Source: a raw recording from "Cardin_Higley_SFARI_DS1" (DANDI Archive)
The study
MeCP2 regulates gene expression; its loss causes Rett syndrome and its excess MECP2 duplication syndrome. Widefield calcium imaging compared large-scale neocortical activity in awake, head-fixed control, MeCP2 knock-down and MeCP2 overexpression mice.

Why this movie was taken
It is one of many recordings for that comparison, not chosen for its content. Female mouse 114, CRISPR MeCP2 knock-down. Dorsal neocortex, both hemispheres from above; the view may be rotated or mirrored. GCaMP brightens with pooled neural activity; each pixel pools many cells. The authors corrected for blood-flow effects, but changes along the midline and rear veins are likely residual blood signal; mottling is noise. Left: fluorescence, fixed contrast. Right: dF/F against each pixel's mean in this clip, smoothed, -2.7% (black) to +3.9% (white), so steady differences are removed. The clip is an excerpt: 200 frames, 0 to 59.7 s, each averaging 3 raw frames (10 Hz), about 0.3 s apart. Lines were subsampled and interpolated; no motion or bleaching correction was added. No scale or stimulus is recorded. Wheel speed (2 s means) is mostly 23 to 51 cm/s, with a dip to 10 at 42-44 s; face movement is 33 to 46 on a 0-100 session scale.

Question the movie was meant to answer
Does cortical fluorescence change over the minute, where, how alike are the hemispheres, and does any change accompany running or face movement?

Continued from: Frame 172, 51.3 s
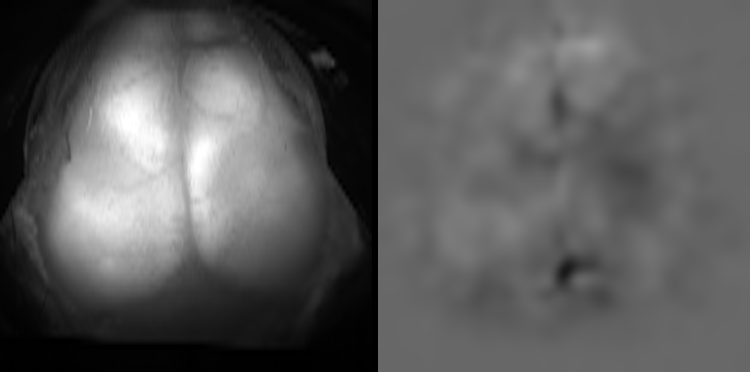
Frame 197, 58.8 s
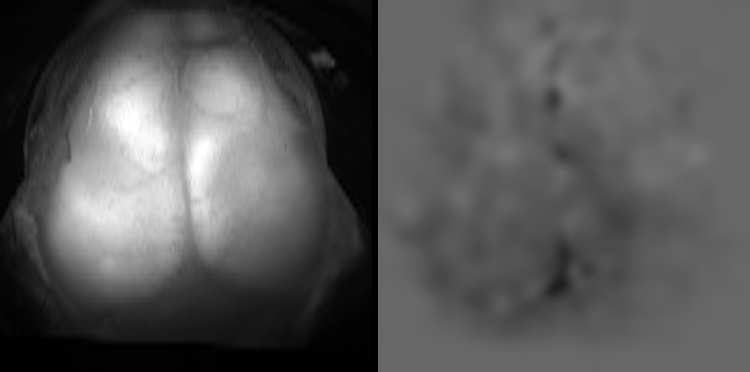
Cortical neurons show only weak, shared rises and falls as the minute nears its end, all under about 0.6%, and no rear-weighted surge appears. Both hemispheres are faintly raised at 51.9 s and again at 53.4 to 53.7 s, most clearly at the frontal tip, and frontal cortex stays slightly raised at 55.2 s. Rear cortex is mildly low by 56.4 s and both hemispheres are low at 57.3 to 57.6 s. They rise briefly to about 0.4% at 58.2 s and slip just below average again at 58.8 s, most clearly in middle and rear cortex. Waxing and waning arousal or thalamic drive could do this.

The sinus junction is mostly dark but flickers, rising above average at 51.9, 55.5 and 58.2 s, when the cortex is also up. It is more than 2% down at 52.5 and 56.1 s, when cortex is near average, so venous absorption does not simply set the cortical signal, though blood probably contributes at 57.6 s, when the midline darkens along with cortex. The hemispheres match only loosely: one is slightly higher at 52.5 s but lower at 57.6 s, arguing against a fixed imbalance. Running continues, so stopping does not explain the late fall.

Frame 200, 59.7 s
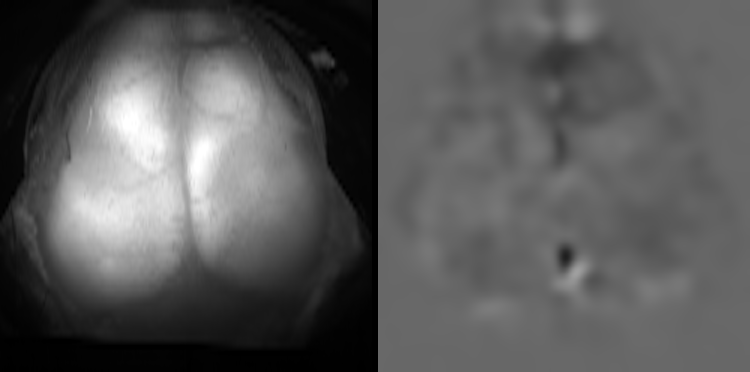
The minute ends with one more brief, shared dip of about 0.8%, and cortical neurons are back near average at 59.7 s. At 59.1 s both hemispheres fall again as the sinus junction and one rear arm go deeply dark. By 59.4 s the midline sinus has turned bright along most of its length while lateral and rear cortex stay low on both sides. As at 49.2 s, the large vein clears before the cortex, which fits venous pressure passing later through smaller vessels, or a brief loss of shared arousal or thalamic drive. The side-by-side dark and bright spots left at the junction, and a bright frontal tip beside slightly low frontal cortex, suggest slight brain displacement.

Across the clip, the hemispheres mostly change together, in swings lasting a second or two, and the largest are mixed with vein signals. The 42-44 s slowing coincided with the clearest local change, and a milder slowing at 50-52 s with another fall, but many swings came during steady running. This single knock-down mouse cannot show what MeCP2 loss does.

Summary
Cortical GCaMP reports pooled calcium in neurons, which callosal, thalamic and neuromodulatory inputs normally coordinate across hemispheres. In this running knock-down mouse, both hemispheres stayed within 0.5% of their average for about 70% of the minute, making shared swings of a second or two. Five rear-weighted surges, peaking at 10.2, 15.3, 24.6, 35.1 and 43.8 to 44.4 s, filled the rear sinus, passed the rear cortical margin and mostly subsided within a second. Fixed structures and fine vessels barely moved, so displaced venous blood, or the brain rising or tilting, probably explains their peaks better than sideways movement. Wider cortical rises followed the sinus peak by 0.6 s at 10.8 and 25.2 s and may be partly neuronal. A fall at 32.4 s nearly reversed the surge pattern. Briefer shared dips of about 1 to 1.5% came at 0.6, 20.4, 22.5, 26.4, 28.2, 30.3, 48.9 and 50.7 s; the veins were darkest in most, but the midline stayed at its average at 26.4 s, where lost arousal or thalamic drive fits best. Frontal and medial cortex dipped at 42 to 43.2 s as the mouse slowed. Neurons showed no lasting change of state.

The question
The movie answers partly. Cortical fluorescence changes repeatedly, most strongly around the rear sinus and adjoining rear cortex, and more evenly at 20.4, 26.4 and 48.9 s. The hemispheres change closely together (correlation 0.86 to 0.97 between matching areas), with small, shifting differences in depth. The frontal and medial dip at 42 to 43.2 s coincides with the lowest running speed and face movement of the minute, and the fall at 50.7 s with a milder slowing to 23 cm/s. Otherwise frontal signal barely follows speed (correlation 0.42, about 0.1 without the 42-44 s slowing), and face movement shows no firm relation to the cortical average. In another minute from this mouse, with fuller stops, frontal signal follows speed strongly (0.88), so the link is probably real but rarely tested here. How much is neuronal remains unresolved: even calcium-insensitive GFP changes fluorescence at running onset in mice (PMC12119086). One animal cannot show an effect of MeCP2 loss.

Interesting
1. The five surges were irregular, 5 to 10.5 s apart, with none in the last 15 s, and all but the first followed a dark sinus. A postural or straining movement that empties the sinus could cause them. Low confidence in the cause. Breathing records, paw video and the calcium-independent channel around each surge would test it.

2. The rear sinus sometimes changed before cortex (34.5, 48.3 s), and the midline recovered first at 49.2 and 59.4 s, although over the whole minute sinus and cortex change mostly in the same frame. Venous pressure reaching small vessels later could mimic neuronal dips. Low confidence. Film faster than 0.3 s per frame, and in mice expressing GFP.

3. The dip at 42 to 43.2 s formed mirror-image patches over probable motor and limb somatosensory cortex, largely sparing lateral cortex, and the same patches darken when this mouse stops in another recording. Reduced limb drive could cause this, although in other mice spontaneous stopping left activity raised (PMC10120783). Moderate confidence in the pattern, low in the cause. Align many stops to paw video, with atlas registration, in control mice too.

